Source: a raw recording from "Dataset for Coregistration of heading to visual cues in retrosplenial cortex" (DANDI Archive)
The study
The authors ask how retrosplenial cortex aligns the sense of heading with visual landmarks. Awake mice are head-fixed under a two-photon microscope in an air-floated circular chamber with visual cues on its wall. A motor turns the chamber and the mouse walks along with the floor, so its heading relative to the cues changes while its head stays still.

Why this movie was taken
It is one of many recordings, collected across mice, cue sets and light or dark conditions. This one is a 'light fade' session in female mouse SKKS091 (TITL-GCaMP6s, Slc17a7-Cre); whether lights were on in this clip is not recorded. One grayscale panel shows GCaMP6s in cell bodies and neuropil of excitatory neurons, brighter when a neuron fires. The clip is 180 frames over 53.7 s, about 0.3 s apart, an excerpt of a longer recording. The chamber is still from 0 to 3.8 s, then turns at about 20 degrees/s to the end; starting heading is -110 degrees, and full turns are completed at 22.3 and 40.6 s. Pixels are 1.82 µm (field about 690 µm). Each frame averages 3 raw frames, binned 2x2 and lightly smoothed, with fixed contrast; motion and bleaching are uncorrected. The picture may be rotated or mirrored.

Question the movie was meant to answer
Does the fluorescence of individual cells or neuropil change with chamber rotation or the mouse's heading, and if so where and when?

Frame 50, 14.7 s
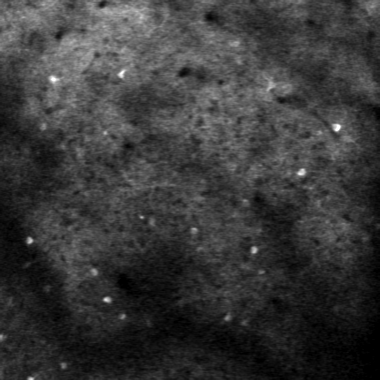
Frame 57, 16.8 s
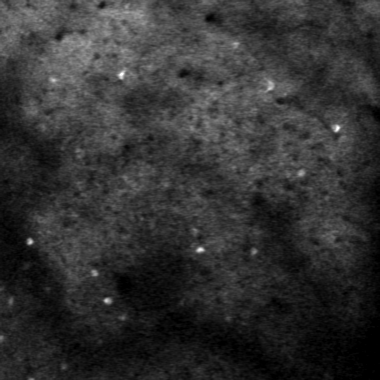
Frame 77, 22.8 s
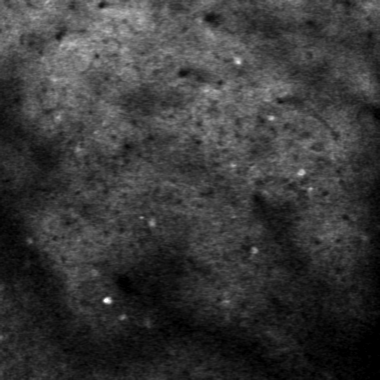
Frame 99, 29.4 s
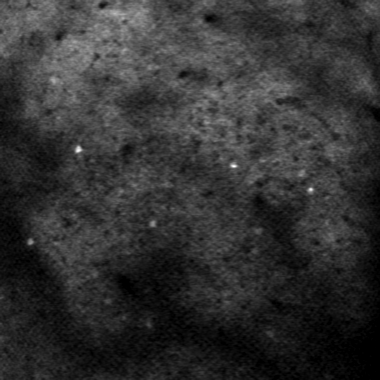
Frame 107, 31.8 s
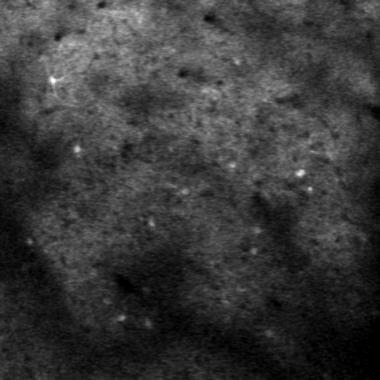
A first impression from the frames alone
Ensemble switching keeps time with tissue movement better than with heading, and both slip together on the third turn. Seen (times from the notes): the second cluster cell comes on at 13.2, 22.5, 31.8, 42.3 and 51.6 s. The tissue moves at 12.9, 22.2, 31.5 and 41.7 s. Cell onset follows each movement by 0.3-0.6 s. When the movement interval stretches from 9.3 to 10.2 s, the cell's interval stretches too, from 9.3 to 10.5 s, although chamber speed is constant. Its onset heading therefore jumps about 30-35 degrees later. The last onset comes 9.3 s after the one before, with no visible movement. Inference: a behavioural rhythm of roughly half a turn, such as repositioning of the paws or bracing, may pace the ensemble. A heading signal that drives both movement and firing is the alternative.

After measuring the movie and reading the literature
Half-turn brain-cell switching coincides with body jolts
In one mouse inside a steadily turning arena, a neuron in retrosplenial cortex switched on six times, about once per half turn: four times just after the brain was jolted and twice without a large jolt, so jolts alone do not set the rhythm, but this clip cannot tell arena heading from an unseen body rhythm.

What cannot be tested comes first. The chamber turns at one speed, so a half turn (9.1 s) and an unseen bodily rhythm of about 9 s look alike. There is no video, gaze or light record, and every movie offered has about the same speed.

The reported times are real. The tissue shifts abruptly at 12.6, 21.9, 31.2 and 41.4 s, and the cell at (303,173) is next seen on at 13.2, 22.5, 31.8 and 42.3 s, then at 51.3 s. On those four half-turns the lag to movement is tighter than the heading of onset: SD 0.15 against 0.81 s. That supports the reader.

The claim weakens over all six half-turns. An omitted onset at 4.8 s precedes the first shift by 1.8 s, and the one at 51.3 s follows no large shift; so 2 of 6 onsets do without. None of three smaller shifts switches the cell on from baseline. All six onsets fall between 72 and 108 degrees when headings are folded at 180 (R 0.88).

Imaging contributes. The excerpt averages three raw frames and is uncorrected for motion. At 4 of 4 large shifts focus is lost for 0.6-0.9 s and active cells go dark, so an onset inside the gap is read only when the plane returns. Averaging limits timing to 0.3 s. Neither produces the onsets at 4.8 and 51.3 s, which occur in a stable image.

Across cells, 3 of 4 large shifts recruit no excess: 17, 26 and 13 steps against 13.8 expected; the fourth, with 100, is a broad burst. Of 14 peaks that follow shifts, 3 step up at 4.5-5.1 s, 6 near 51-52 s and 0-1 after each smaller shift. The 3 and 6 are within chance, so many-cell support for heading over movement is also weak. First-cluster cells do not keep a fixed heading, and (107,300) skips two half-turns.

The ordinary account remains the most likely, at about 55%. The authors describe A-B-A-B walls and cells with two peaks half a turn apart, and 14 of 366 peaks here repeat by half turn against 2.5 in shuffles. The wall type and light state of this clip are inferred. None of the five other movies repeats half-turn shifts; the one same-field recording is at another depth.

Nearest opened paper: the source itself, PMC10082791; twofold tuning and darkness drift are also published. Left open is a heading offset of 20-40 degrees after one jolt and burst. With one event and counts within chance, it is untested. The full recording with video, depth tracking and a second speed would decide.

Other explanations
1. Firing paced by movement or a bodily rhythm, the reader's proposal (about 20%). For: 4 of 4 large shifts are followed by the second cell; tighter lag than heading; 9 of 14 shift-following peaks also step up at 41.4 s. Against: 2 of 6 onsets without a large shift; 0-1 of 14 peaks after each of 3 smaller shifts; 3 of 4 large shifts give no excess of cells (17, 26, 13 against 13.8); shift intervals are not half-turn in any other movie. A hidden rhythm with no tissue shift is not excluded.
2. Axial-motion artefact (about 10% for the whole effect; likely for part of the lag and for one-frame flashes such as (153,221)). For: plane loss at 4 of 4 large shifts; moving frames resemble a different-depth recording slightly more than still frames do (0.45, 0.53, 0.48, 0.49 against 0.43, 0.43, 0.43, 0.46); structure after the burst correlates 0.91 with the early plane, against 0.99 between earlier periods. Against: signals decay over seconds like GCaMP6s, and the 4.8 and 51.3 s onsets occur in a stable image.
3. Heading-signal drift, mainly for the slip (about 10%). For: known in darkness, including in the source paper. Against: lights are switched only in rest periods, and half-turn tuning suggests lights on (inferred).
4. Arousal or startle at 41-42 s. 100 peaks step up there and field mean rises about 20 display units; a similar burst follows 44.1 s in rec_16005564 (64 onset counts). It makes the 42.3 s onset a poor timing point (about 5% as the whole account).

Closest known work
Nearest: PMC10082791 (opened), half-turn tuning under symmetric cues in this dataset; differs in having no alignment to body movement in the parts read. What is left as new is only a possible heading offset after one jolt and burst.
PMC9761682 (opened): rat retrosplenial cells with twofold tuning in twofold symmetric spaces; freely moving, no movement pacing.
PMC10932540 (opened): head-direction ensembles in mouse retrosplenial cortex drift in darkness and shift after cue rotation; freely moving; not after a body jolt.
PMC7438634 (opened): locomotion and visual signals combine in mouse retrosplenial neurons; treadmill, no heading.
PMC7318612 (opened): axial motion during running creates false signals in two-photon imaging; synapses in visual cortex.
PMC10060160 (search abstract only, not opened): head-direction population in drift and reorientation.

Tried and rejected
First registration run failed on a library argument; replaced by own cross-correlation. The first onset count around shifts (20, 47, 22, 117 against 3-12 before) suggested movement recruitment, but counting across the blind frames removed the excess at 3 of 4 shifts. Testing pacing in rec_16005564: lateral field matches (r 0.46 against 0.08-0.10 for flips), but within-movie correlation is 0.91-0.99, so depth differs and the result was not used. The population shift decoder is only weak: it also gave +30 degrees for the still period. An ROI at (258,254) overlapped (255,251) and was dropped. rec_16005569 shows a different field.

